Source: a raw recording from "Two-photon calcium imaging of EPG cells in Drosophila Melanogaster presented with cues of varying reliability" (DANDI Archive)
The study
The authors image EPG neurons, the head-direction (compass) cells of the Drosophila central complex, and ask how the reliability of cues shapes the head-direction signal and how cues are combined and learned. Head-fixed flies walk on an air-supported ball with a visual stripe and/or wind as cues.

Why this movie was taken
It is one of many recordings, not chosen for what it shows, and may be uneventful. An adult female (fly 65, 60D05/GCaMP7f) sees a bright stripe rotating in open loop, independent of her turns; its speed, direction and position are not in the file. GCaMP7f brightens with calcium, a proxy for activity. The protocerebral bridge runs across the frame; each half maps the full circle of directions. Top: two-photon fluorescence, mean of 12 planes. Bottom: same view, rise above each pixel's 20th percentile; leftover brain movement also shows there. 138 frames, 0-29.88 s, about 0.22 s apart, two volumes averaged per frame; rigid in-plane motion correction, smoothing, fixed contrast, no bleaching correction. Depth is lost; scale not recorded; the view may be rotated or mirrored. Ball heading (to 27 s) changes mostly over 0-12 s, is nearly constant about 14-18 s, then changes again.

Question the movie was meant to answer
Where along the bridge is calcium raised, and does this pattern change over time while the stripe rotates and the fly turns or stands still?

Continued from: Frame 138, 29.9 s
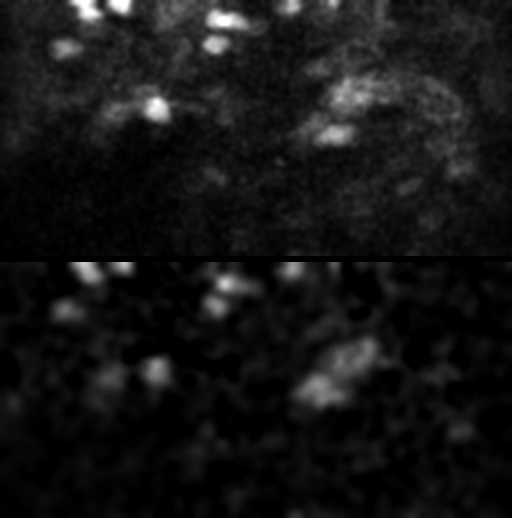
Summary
EPG neurons hold the fly's sense of heading as a bump of activity, thought to be sustained by local excitation and broad inhibition and moved by turning and visual input. The bridge carries two copies. In one half, GCaMP7f first marked a medial bump (0.4-4.8 s), which made a brief lateral excursion at 5.2-5.9 s and re-formed medially by 7.2 s. After a weak, patchy phase at 9.2 s it gathered medially, then travelled roughly three glomeruli to the lateral arch (11.6-12.9 s). It dimmed near 14.4 s, recovered in the same place, and stayed near the lateral shoulder until about 17.4 s. It collapsed by 18.3-18.8 s, re-formed closer to the midline at 19.2 s, and slid medially until 21.2 s. It swept back to the arch at 21.6-21.8 s, held there until about 23.6 s, swung out and back, and ended spanning the medial patches and medial arch (29.9 s). When visible, the partner shifted the same way across the bridge.

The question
The movie answers partly. Calcium is raised mainly from the midline to the lateral shoulder in one half, with a partner mid-bridge in the other, and the pattern clearly changes. It follows turning only at times. Over 0-12 s the fly turned about 570°, yet the bump stayed mostly medial; its large swing at 11.1-12.9 s and its there-and-back excursion at 24.4-26.2 s came with little or no turning. At 20-22 s, by contrast, it slid one way during an 82° turn and back during a 146° reversal, and the 57° turn at 26-27 s again accompanied medial travel. While the ball was still (13-18 s) the bump mostly held its place, though it dimmed and recovered. Stripe position is missing and ball heading ends at 27 s, so the driver of the other shifts is unresolved. The first frame is unreliable, and the poorly sampled far-lateral bridge and the steady bright spot make weak peaks, including the apparent wraps at 9.2 and 28.4-28.8 s, uncertain.

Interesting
1. The bump often weakened or broadened around shifts (5.9, 18.8, 21.6, 24.4 s). Competition among EPG neurons may loosen when cues conflict; fast motion, slow calcium decay and averaging could mimic this. Moderate confidence in the pattern, low in the cause. Test: align bump height and width to stripe and turning speed, with faster imaging.
2. The bump shows no regular rotation. In three other flies shown a rotating stripe its pattern recurred about every 2 or 4 s, in one of them while the fly stood still. This fly's compass may weight the stripe weakly, or the stripe and imaging quality may differ. High confidence that no regular cycle is seen, low in the cause. Test: compare bump with stripe position, at several stripe brightnesses and in darkness.
3. Round bodies outside the bridge brighten with particular bump positions: one when the bump is near the arch's medial end, another when it is lateral (13-19 s), with the same preferences in a second recording of this fly. They could be EPG cell bodies sharing the activity of single glomeruli; brain movement in depth is a weaker alternative. Moderate confidence. Test: trace them in an anatomical stack, and image with a calcium-insensitive red marker.

